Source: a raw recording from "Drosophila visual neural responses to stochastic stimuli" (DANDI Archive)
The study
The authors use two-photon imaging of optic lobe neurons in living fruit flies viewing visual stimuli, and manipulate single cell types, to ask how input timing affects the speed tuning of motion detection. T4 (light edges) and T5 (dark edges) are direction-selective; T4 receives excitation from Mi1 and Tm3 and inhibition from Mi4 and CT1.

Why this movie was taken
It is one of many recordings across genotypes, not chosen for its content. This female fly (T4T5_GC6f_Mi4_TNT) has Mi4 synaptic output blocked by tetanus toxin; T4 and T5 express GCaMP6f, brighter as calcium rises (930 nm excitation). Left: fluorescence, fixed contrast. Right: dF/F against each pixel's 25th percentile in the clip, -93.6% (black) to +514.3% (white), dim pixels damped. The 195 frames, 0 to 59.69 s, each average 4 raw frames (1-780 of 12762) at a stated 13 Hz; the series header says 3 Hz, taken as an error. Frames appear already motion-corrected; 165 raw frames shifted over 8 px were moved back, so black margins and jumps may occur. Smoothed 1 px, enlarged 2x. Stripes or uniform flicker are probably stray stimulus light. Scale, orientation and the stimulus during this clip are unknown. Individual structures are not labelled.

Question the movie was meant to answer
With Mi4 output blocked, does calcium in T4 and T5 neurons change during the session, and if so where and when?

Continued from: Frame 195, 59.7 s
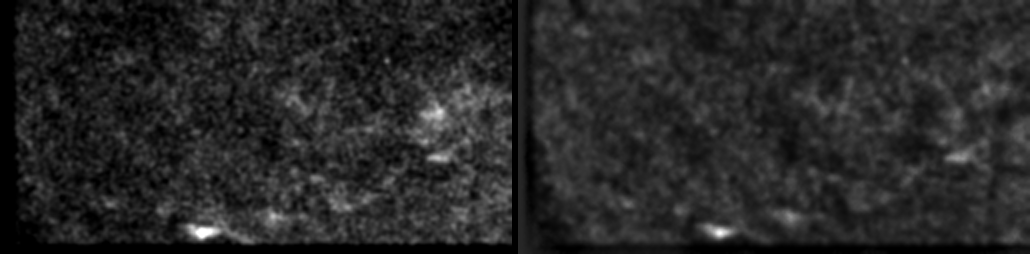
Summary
T4 and T5 compare light-edge (T4) or dark-edge (T5) signals from neighbouring points in space, and GCaMP6f reports the resulting calcium. Mi4 normally inhibits T4; here tetanus toxin blocks its release, which should affect T5 less directly.

The tissue responds in four rounds. From 11.1 to 12.9 s activity crosses from the strip side of the imaged area to the end of the outer arm, then decays by 14.2 s. A weaker round at 22 to 25 s lights the central neuropil, a kinked fibre and, at 23.7 s, a branched cluster. From 32.3 to 35.7 s a strong response crosses the opposite way, from the outer arm through a branched process and granular arbor to the strip. At 46.8 to 48 s small spots and a pair of long fibres light briefly. Five other flies, three of them controls, show local bursts near the same times, so a shared stimulus probably drives them. Between rounds the brain wanders in depth, and most small spots that come and go cannot be separated from that.

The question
Yes: with Mi4 output blocked, T4/T5 calcium probably does change, mainly in sweeps at 11.1 to 12.9 s and 32.3 to 35.7 s and more weakly at 22 to 25 s and 46.8 to 48 s. The change is local and passes from group to group; there is no convincing simultaneous rise of the whole population. The evidence is the fixed position of the straight fibre through 33.8 s, decay over about half a second, reversed direction of the two strong sweeps, and matching times in other flies. Movement and frame shifts blur the shapes. A uniform lift after 12 s and 35 s is probably stray stimulus light. A slow rise in one cluster (3.4 to 5.5 s) and processes at the upper central neuropil (42 to 44 s, 53 to 56 s) remain ambiguous. Because controls respond at the same times, and the stimulus and imaging plane are not matched, the movie cannot show whether Mi4 block changes the size or speed of these responses.

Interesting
1. The two strong sweeps run in opposite directions across the same tissue. They could be retinotopic responses to an edge moving one way and then back. I am fairly confident that they are stimulus-driven, less so of the exact stimulus. The stored stimulus times, or edges shown in known directions, would test this.

2. The side strip lights in the rounds near 12 and 34 s, when the field brightens, but not near 24 and 47 s, here and in three other flies. It could be the T4 dendrite layer responding to light edges, with T5 answering dark edges in the other rounds. My confidence is moderate to low. Separate T4 and T5 lines, with a z-stack to identify the strip, would distinguish them.

3. Frame shifts and empty margins often accompany the bursts. The bright, moving pattern may mislead the stored alignment, or the stimulus may make the fly struggle. I am unsure. A calcium-independent red marker in T4/T5, with video of the fly, would separate these and allow response sizes to be compared between Mi4-blocked and control flies.

